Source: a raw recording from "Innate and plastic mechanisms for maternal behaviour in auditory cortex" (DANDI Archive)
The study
Mouse pups away from the nest emit ultrasonic distress calls, and virgin females can learn to retrieve them while co-housed with a mother and litter. The authors imaged calcium in excitatory or inhibitory neurons of auditory cortex in female mice during pure tones, recorded pup calls, and calls morphed to be faster or slower, to ask how much call sensitivity is innate and how experience and oxytocin shape it.

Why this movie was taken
It belongs to a control set for repeated call exposure under the microscope on three consecutive days. Mouse NV119 (C57BL/6) is a pup-naive virgin female, never co-housed; this is day 1. Tempo-morphed calls (changed interval between syllables) were played, but sound times are not stored. The session label includes 71b, listed as a prototype call; the rest of the label is not explained. One grey panel shows in vivo two-photon imaging of a calcium indicator (type not recorded) in excitatory neurons; cells brighten as calcium rises with firing. The clip covers 59.14 s, 232 frames about 0.26 s apart, from raw frames 286-519 of 820, so 0 s is not the recording start. Three-frame running mean (0.8 s), slight smoothing, fixed contrast, 1.5-fold enlargement; no motion or bleaching correction. Scale unknown; orientation may be rotated or mirrored.

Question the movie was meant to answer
Does fluorescence of individual cells change while morphed calls are played and, if so, which cells, when and how strongly, as distinct from noise, movement or whole-field changes?

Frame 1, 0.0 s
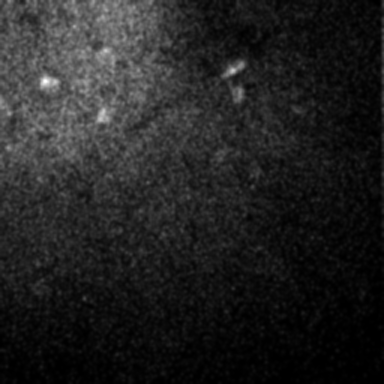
Excitatory neurons of the auditory cortex, mostly pyramidal cells, are being watched in a living virgin female that has never cared for pups. Sound reaches these cells through thalamic and local cortical synapses. When a cell fires, voltage-gated channels admit calcium, which binds the indicator and brightens the soma; in other work, such transients rise quickly and decay over about a second, and local inhibition often keeps cortical responses sparse. Changing the interval between syllables asks whether this inexperienced circuit responds to call rhythm.

At this moment only a few cells stand out: a compact soma and a fainter, wedge-shaped one lie in the brightest neuropil, while an elongated profile and a dimmer neighbour form a pair in darker tissue. They may hold raised calcium from recent firing, but one frame cannot separate that from strong indicator expression or an unhealthy, calcium-loaded cell. The diffuse glow around them probably comes from labelled dendrites and axons, and its steep fall across the field more likely reflects uneven expression or optical access than graded activity. Dark round gaps could be weakly labelled or quiet somata, and the dark streaks probably blood vessels. Most neurons are therefore invisible at rest, so a response should appear as a brief, cell-confined rise.

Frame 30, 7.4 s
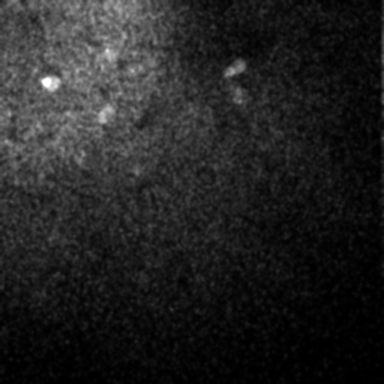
The compact soma fires in repeated bursts, each admitting calcium through voltage-gated channels before pumps and exchangers have cleared the last load. It brightens three times, peaking near 2.3, 4.6 and 6.7 s and falling by a little under half between peaks; the last rise more than doubles its signal in under a second. Permanent calcium overload would not cycle like this. The neuropil near it rises only about 5% with the first burst and not with the others, so these are changes of one cell rather than of the whole field.

The elongated cell also clears and reloads calcium. It loses nearly half its signal in the first second, fades slowly to its weakest at 6 to 7 s, and then brightens abruptly between 7.2 and 7.4 s, as a new burst would produce. Its close neighbour keeps a weak, nearly steady signal and does not follow this cycle. The wedge-shaped cell holds its brightness; its changing outline is no larger than photon grain would give, so it is poor evidence of tissue movement. Without sound times, each burst could be call-evoked or spontaneous.

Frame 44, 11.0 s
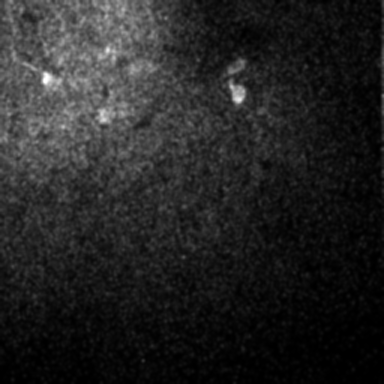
The two paired neurons fire at different times: the elongated cell brightens further to about 7.9 s, then loses half of its rise in little over a second, probably as pumps and exchangers clear its calcium. By 11.0 s it keeps about two fifths of its peak, mostly as a rim, consistent with indicator in cytoplasm around a darker nucleus. Its neighbour stays weak until about 10.0 s, then brightens between 10.2 and 11.0 s to more than three times its earlier level, filling its soma and a short process, probably the base of a dendrite. A burst of spikes invading that dendrite would explain this, and its earlier dimness was therefore not simply poor expression.

The compact soma dims until about 9.2 s, brightens again near 10 s, and by 11.0 s shows a thin attached process, probably its dendrite. The neuropil also rises by about 5 to 7% from 9.7 to 11 s, a small, broad change that could be shared network activity or a slight tissue displacement. It is far smaller than the neighbour's rise, so that rise is a cell's own, whether call-evoked or spontaneous.

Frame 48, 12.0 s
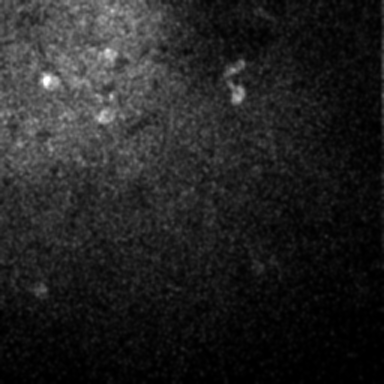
Calcium is raised at several scattered sites within about a second, as brief shared drive to a few neurons could produce. The lower cell of the pair peaks near 11.3 s and loses about a third of its signal by 12.0 s, as expected of a short burst followed by clearance. The compact soma brightens by about a fifth up to 11.8 s while its dendrite fades from view. Two small bright spots near the wedge-shaped cell appear by 11.3 s, are strongest around 11.5 s and fade by 12.0 s, probably short lengths of dendrite or axon. A previously invisible soma far from these cells lights from 11.5 s and is brightest at 12.0 s, and a fainter one appears farther across the dark tissue.

The broad neuropil rise of the preceding second is back near baseline by 12.0 s, so the distant soma is not simply following the whole field. A small depth change cannot be excluded, especially for the thin processes, but the surrounding tissue texture stays alike and shifts sideways by only a few hundredths of a soma width. The wedge-shaped cell shows a darker centre, its nucleus, which usually excludes the indicator; it is better called ring-like.

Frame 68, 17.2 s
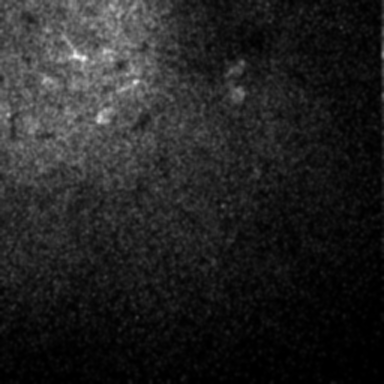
The compact soma, which had fired repeatedly since the start, is probably clearing calcium as its bursts stop. It loses about two thirds of its signal between 12.0 and 14.1 s and stays weak apart from a small partial recovery near 15.6 to 15.9 s. The distant soma falls by half within about a second and fades over 2 to 3 s, the time course of a calcium transient.

The paired cells diverge again: the elongated one brightens from 12.5 s to a peak at 13.3 s, then loses nearly half by 14.3 s while its neighbour declines slowly. Its outline keeps about the same width throughout, so a short burst explains this better than a change of focus.

From 16.6 s a branched process and a separate thin one ending in a bright spot light up together, and both stand out at 17.2 s. They are probably dendrites, perhaps of one neuron, taking in calcium during spikes or synaptic input. The surrounding tissue texture stays as similar as at quieter moments, which does not suggest a large movement, although a slight depth change could add to the brightness of such thin structures.

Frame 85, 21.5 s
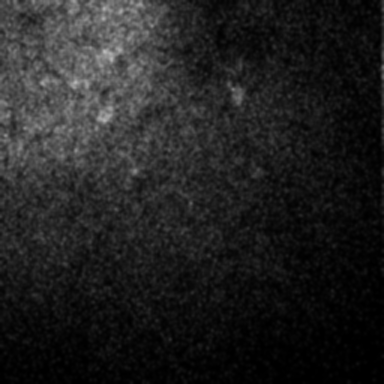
The excitatory neurons show no clear new somatic burst in this interval, and calcium in the two bright processes probably clears. Both fade between 17.2 and 17.9 s, just as they had appeared together. Branches of one neuron would clear calcium at the same time, and in other work thin dendrites clear it faster than somata do [PMC6664352]; a slight change of depth could also remove both at once, but the tissue around them looks much the same before and after.

The ring-like cell keeps a fairly steady signal. It probably reports resting calcium in well-labelled cytoplasm, since a burst should produce a rise and decay.

The upper, elongated cell of the pair fades gradually and is nearly lost by 20.7 s, a slow tail that calcium clearance and indicator unbinding could give. Its lower neighbour sinks slightly and then holds a low, steady level. The neuropil rises briefly by about 4% near 18.9 s with no matching event in the bright cells, then falls back, so there is no sign of a strong synchronous response.

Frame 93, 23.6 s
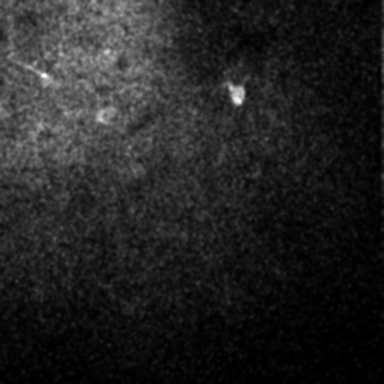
The lower cell of the pair probably fires a burst here, its spikes opening calcium channels faster than pumps can clear the ion. It stays at its low level until about 22.8 s, then rises by 23.3 s and reaches about four times that level by 23.6 s, filling its soma and the short process at its upper end, as in its earlier rise around 11 s. The upper, elongated cell stays nearly invisible, so the pair again acts separately.

The compact soma's dendrite reappears at the same time, by 23.3 s, running from a bright point at the soma's shoulder; it is the process seen at 11.0 s. The soma itself stays weak, so spikes or synaptic input may have loaded mainly the dendrite and its base. Both joint appearances coincide with a small neuropil rise, here about 5%, which suggests shared input to this patch of cortex. The tissue hardly changes position, and the ring-like cell keeps its brightness, so refocusing explains the lower cell's rise poorly. Whether a call drove it remains unknown.

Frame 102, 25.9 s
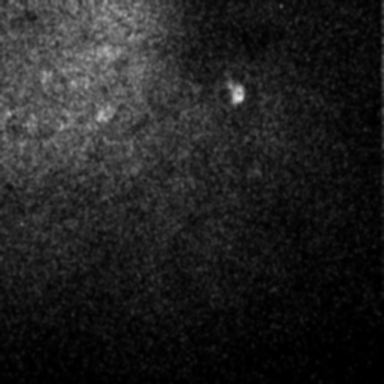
The lower cell of the pair completes its rise and begins clearing calcium, which strengthens the case for a real burst of spikes. Its soma and the short process at its upper end brighten to a peak around 24.1 s, about six times the level before the burst, with a saturated core that hides the true maximum. It then falls by about 40% by 25.9 s, as pumps remove calcium, though some continued firing or slow release of calcium by the indicator could stretch the decline. A small darker centre emerges as the cell dims, probably the nucleus, which usually excludes the indicator.

The compact soma's dendrite fades by about 24.8 s and the soma returns to its weak level. The tissue slides sideways slightly around this time, by about a twentieth of a soma width, so displacement may help hide the dendrite; dendritic calcium clearance would look the same. The lower cell's smooth decline continues across that shift, so it probably reports calcium. The upper cell does not join in, and the small neuropil rise that came with the burst is gone by 25 s.

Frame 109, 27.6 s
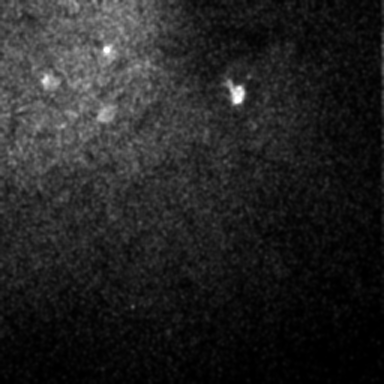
The lower cell of the pair probably fires a second burst before its first calcium load has cleared. Its soma dims until about 27.1 s, as pumps and exchangers would produce, then doubles within half a second by 27.6 s, with the short process at its upper end bright again. The upper cell still does not join.

Two other cells rise with it within about the same half second: the compact soma, which roughly triples from its weak level, and a small soma above the ring-like cell, brightest at one edge. The neuropil rises too, by several per cent from its preceding low. Shared synaptic input, perhaps from a call, could recruit cells and neuropil together, making this the best candidate so far for a coordinated response; in other work neuropil signal reflects local network activity [PMC6664352].

Movement competes weakly with that reading. The surrounding texture and the position of the tissue stay nearly constant through the rise, and the ring-like cell keeps its usual brightness, although a slight depth change cannot be ruled out. The order of the rises cannot be resolved through the 0.8 s averaging.

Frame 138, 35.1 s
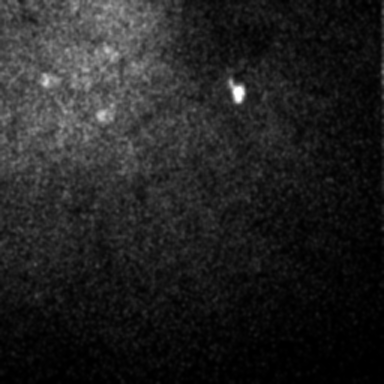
The lower cell of the pair probably keeps firing, or fires repeated bursts, so calcium enters nearly as fast as pumps can remove it. It peaks between 28.2 and 28.9 s and stays intense through 35.1 s, yet its saturated area shrinks to about a third, so calcium is slowly falling. It dips at 32.3 s and recovers by about a quarter at 33.0 s, possibly another burst. This outlasts a typical single transient; saturation could hide separate bursts, and slow clearance in a stressed cell is also possible.

The cells that rose together at 27.6 s decline at their own rates: the compact soma dims within about a second, while the small soma above the ring-like cell reaches twice its resting signal near 28.2 s and decays over 2 to 3 s, as a calcium transient would.

The compact soma then rises fourfold from 32.3 to 33.5 s, with its dendrite visible around a bend, and both decline by 34.8 s. The tissue makes its largest sideways shift at this moment, under a tenth of a soma width, and its texture changes briefly. Displacement therefore may expose the dendrite and exaggerate both this rise and the lower cell's recovery.

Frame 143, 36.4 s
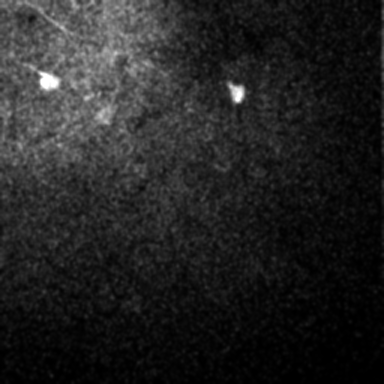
The compact soma probably fires a burst, with spikes admitting calcium into the cell body and into the dendrite now clearly attached to it. The dendrite emerges first, from 35.3 to 35.8 s, while the soma gains only about a quarter; the soma then more than doubles between 35.8 and 36.4 s until it looks saturated. Synaptic input could load the dendrite before the soma fires strongly, but the 0.8 s averaging blurs the true order.

A separate long, thin process also lights up by 36.1 s, and the neuropil near the soma rises by about 4 to 5% as the burst begins. Such a joint rise fits shared local activity, as at 23.6 and 27.6 s. A slight depth change could instead expose both processes, but the tissue's sideways position is nearly steady and the later surge in the soma is far larger than the change around it.

The lower cell of the pair stays bright but dims slightly, so it does not share the rise. This makes the surge a strong candidate for one cell's own firing, evoked or spontaneous.

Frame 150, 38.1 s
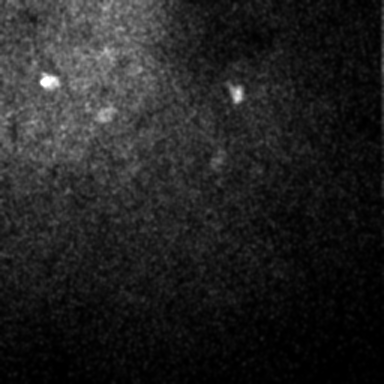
The compact soma probably still holds calcium from its burst, which strengthens the case that it really fired. It peaks near 36.6 s, then its saturated area shrinks by more than half and its mean signal by about a fifth by 38.1 s, consistent with clearance by pumps and exchangers slowed by some continuing firing; saturation hides part of the fall. Its dendrite is mostly lost by 37.4 s, and the separate long process fades over the same period. Thin dendrites can clear calcium faster than a soma [PMC6664352], and a small depth change could also remove both, so the movie does not decide between them. The soma's own smooth decline favours real calcium there.

A faint soma-like patch below the pair brightens by 37.4 s and stays up through 38.1 s. It lights about a second after the compact soma's surge, when the neuropil has already returned to baseline, so it is probably another cell firing weakly. The lower cell of the pair loses about a quarter to a third of its signal, a steady decline that fits calcium clearance after its long activity.

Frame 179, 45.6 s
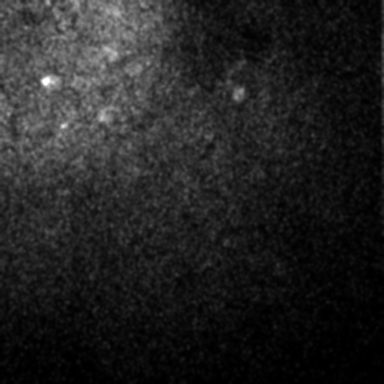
The compact soma probably fires a second burst before clearing its first calcium load. Its signal falls until about 40.2 s, leaving one intense side, holds until 42.0 s, then fills the whole soma by 43.3 s and recedes to little over half of that peak by 45.6 s. The neuropil does not change with this rise and the ring-like cell keeps its brightness, so this burst belongs to one cell; no dendrite stands out this time.

The lower cell of the pair dims gradually from 38.1 s to less than half by 45.6 s, as expected if firing has stopped and pumps and exchangers are removing calcium. This smooth decline makes permanent calcium overload unlikely. The faint rim beside it by 43.0 s may be the upper cell at rest, its nucleus dark.

Tiny spots light at separate sites. The pair near the ring-like cell that lit around 11.5 s lights again at 41.5 s, another spot shines at 41.7 to 42.2 s, and a third from 44.3 s is fading by 45.6 s. They could be brief calcium entry in dendrites or axons, or processes crossing focus. The soma-like patch below the pair returns to baseline over about a second by 39.4 s, as a clearing transient would.

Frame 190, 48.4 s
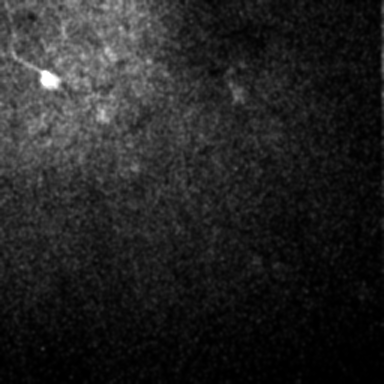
The compact soma probably clears most of its earlier calcium and then fires a strong new burst, with spikes opening calcium channels in the cell body and attached dendrite. It fades to a weak remnant by 47.1 to 47.4 s, then brightens on one side by 47.9 s, with the dendrite already clear. By 48.4 s the whole soma looks saturated, more than three times brighter than a second earlier, and the dendrite can be followed around a bend. Spikes travelling back into the dendrite could light it, though the 0.8 s averaging hides their order.

A real displacement overlaps this rise: the tissue slides sideways by a few hundredths of a soma width and its fine texture changes from about 47.5 s. Movement may therefore help expose the dendrite, as it may have near 33 s. It explains the soma less well, because at 23.3 s the same dendrite was in view while the soma stayed weak.

The lower cell of the pair has settled at a low level and does not respond. The neuropil around the compact soma rises by about 5%, small beside the soma's change but similar to earlier joint rises, so shared input is possible. Whether the burst is call-evoked or spontaneous is unknown.

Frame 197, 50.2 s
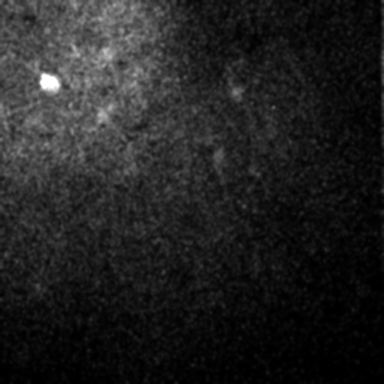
The compact soma probably still holds calcium from its burst, with continued firing or slow clearance keeping it saturated through 50.2 s. Its dendrite shortens from the far end after 48.4 s and is nearly gone by 50.2 s. Thin dendrites can clear calcium sooner than a soma [PMC6664352], but the tissue is also sliding back over these two seconds, so the dendrite may partly be leaving focus. Because the soma stays bright throughout, real calcium remains the better explanation for its signal.

A branched process and a beaded one near the ring-like cell, probably dendrites, brighten together at 49.2 s, are strongest around 49.4 to 49.7 s and fade by 50.2 s. They are the same two that lit and faded together at 17.2 s, when the compact soma was weak, so they need not depend on its firing and may belong to one other neuron. The soma-like patch below the pair rises with them, peaking at 49.7 s, about a second after the compact soma's burst, as it did after the burst at 36.4 s. Shared input could link these sites; the displacement now under way could also expose them together. The pair stays quiet, and the neuropil falls back from its small rise by 50.2 s.

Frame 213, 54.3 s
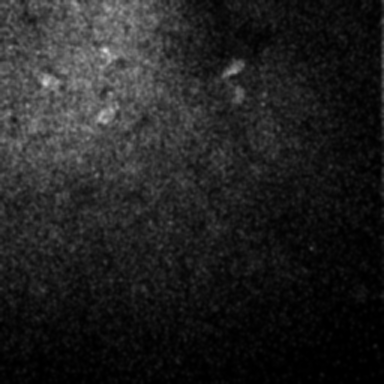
The compact soma has probably stopped its strong firing, and pumps and exchangers are clearing its calcium. It is still intense at 50.9 s, keeps one bright side at 52.2 to 53.0 s, and is only a weak patch by 54.3 s, at about a third of its earlier displayed level. This smooth fall argues against permanent calcium overload, although saturation hid when clearance began. The soma-like patch below the pair also fades slowly.

The upper, elongated cell of the pair becomes active again after being dim since about 20 s. It rises abruptly between 50.9 and 51.7 s, weakens slightly, then rises again to a peak at 53.8 s and has begun to fall by 54.3 s. Two modest bursts would load it with calcium in this way while its lower neighbour stays weak. Its outline keeps nearly the same width as in its earlier bright phases, so a change of focus is not needed to explain it. The branched and beaded processes flicker again near 51.5 s, and a curved process shows only briefly at 53.5 s; either calcium entry or a slight depth change could light them. The neuropil is slightly below its average, so nothing broad accompanies the upper cell.

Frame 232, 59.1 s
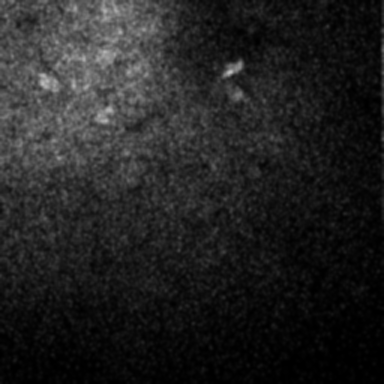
The upper, elongated cell of the pair probably clears part of the calcium from its last rise and then fires a new burst. It dims by more than half from 54.3 to 56.6 s without quite reaching its resting level, lifts from about 57.3 s, more than doubles by 58.1 s and stays bright to 59.1 s. Its lower neighbour stays weak, so the pair again acts separately, and the upper cell's outline keeps its usual width, which favours calcium over refocusing.

The compact soma finishes its decline, almost merging with the neuropil by 56.8 s, as expected once firing stops. Its moderate return, to about three times that minimum by 59.1 s, is more ambiguous, because thin processes cross its position at 57.6 s; it could be the start of a weak burst or a neighbouring process.

Neuropil shows no rise with either change. Across the clip, the compact soma and both paired cells give strong evidence of cell-confined calcium transients. Several bursts of the compact and lower cells, but not those of the upper one, begin with small neuropil rises of about 3 to 7%, so part of their activity may follow shared input. Without sound times none can be attributed to calls.

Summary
Excitatory auditory cortex neurons integrate thalamic and local synaptic input. When they spike, calcium enters and brightens the indicator, then pumps and exchangers clear it. In this movie a few cells do this at different times. The compact soma bursts repeatedly up to 12 s (peaks near 2.3, 4.6, 6.7, 10 and 11.8 s), falls by 14 s, rises moderately at 27.6 and 33.5 s and strongly at 36.4, 43.3 and 48.4 s, then fades by 56.8 s. The lower paired cell rises at 11, 23.3 to 24.1 and 27.6 s, stays intense past 35 s, then declines. Its upper neighbour is bright at 0 s and peaks at 7.9, 13.3, 53.8 and about 58.1 s with a nearly constant outline. The ring-like cell holds a steady signal. Thin processes light briefly, including the compact soma's own dendrite and a branched and a beaded process that twice light together. Sideways movement stays under a tenth of a soma width; displacement is clearest near 32 to 33 and 47.5 to 50 s.

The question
This movie answers the question partly. Individual cells do change: the lower paired cell (about sixfold by 24.1 s, and again from 27.6 s), the compact soma (36.4, 43.3 and 48.4 s) and the upper paired cell rise steeply and decay smoothly. The first two saturate, so their true amplitude is hidden. Their separate timing and size argue against noise or whole-field change alone. The neuropil, however, rises by about 3 to 7% with several bursts of the lower and compact cells (near 11, 23.6, 27.6, 36.4 and 48.4 s) and not with the upper cell's. The small soma above the ring-like cell at 27.6 s, the distant soma at 12 s and the patch below the pair are probable weaker responders; in another recording of this field the same day, the upper cell, the distant soma and the patch also gave separate transients. Small spots remain uncertain. Because sound times are missing, the movie cannot show whether any rise is call-evoked, nor whether tempo matters.

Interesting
1. The neighbouring paired cells are rarely bright together: the upper dominates at 0, 7.9 and 59.1 s, the lower at 24 and 28 s. They might receive different inputs or compete through local inhibition. Confidence is low, because each fires only a few times. Longer recordings with sound times, then paired recordings, could test this.

2. The lower cell stays intense for about 8 s or more after 27.6 s. It could be firing persistently or in repeated bursts, or clearing calcium slowly. I am fairly confident of a prolonged calcium rise, but not of its cause. Cell-attached recording during imaging at lower gain would separate these.

3. Several bursts begin as the neuropil rises slightly, and at 27.6 s three cells rise together. Shared input, from a call or from arousal, could recruit them; in other work locomotion raises ongoing activity in auditory cortex [PMC10499203]. Confidence is moderate that the timing is linked, low about the cause, since movement near 33 and 48 s could contribute. Behavioural video, sound timestamps and a calcium-independent marker, including silent trials, could test it.

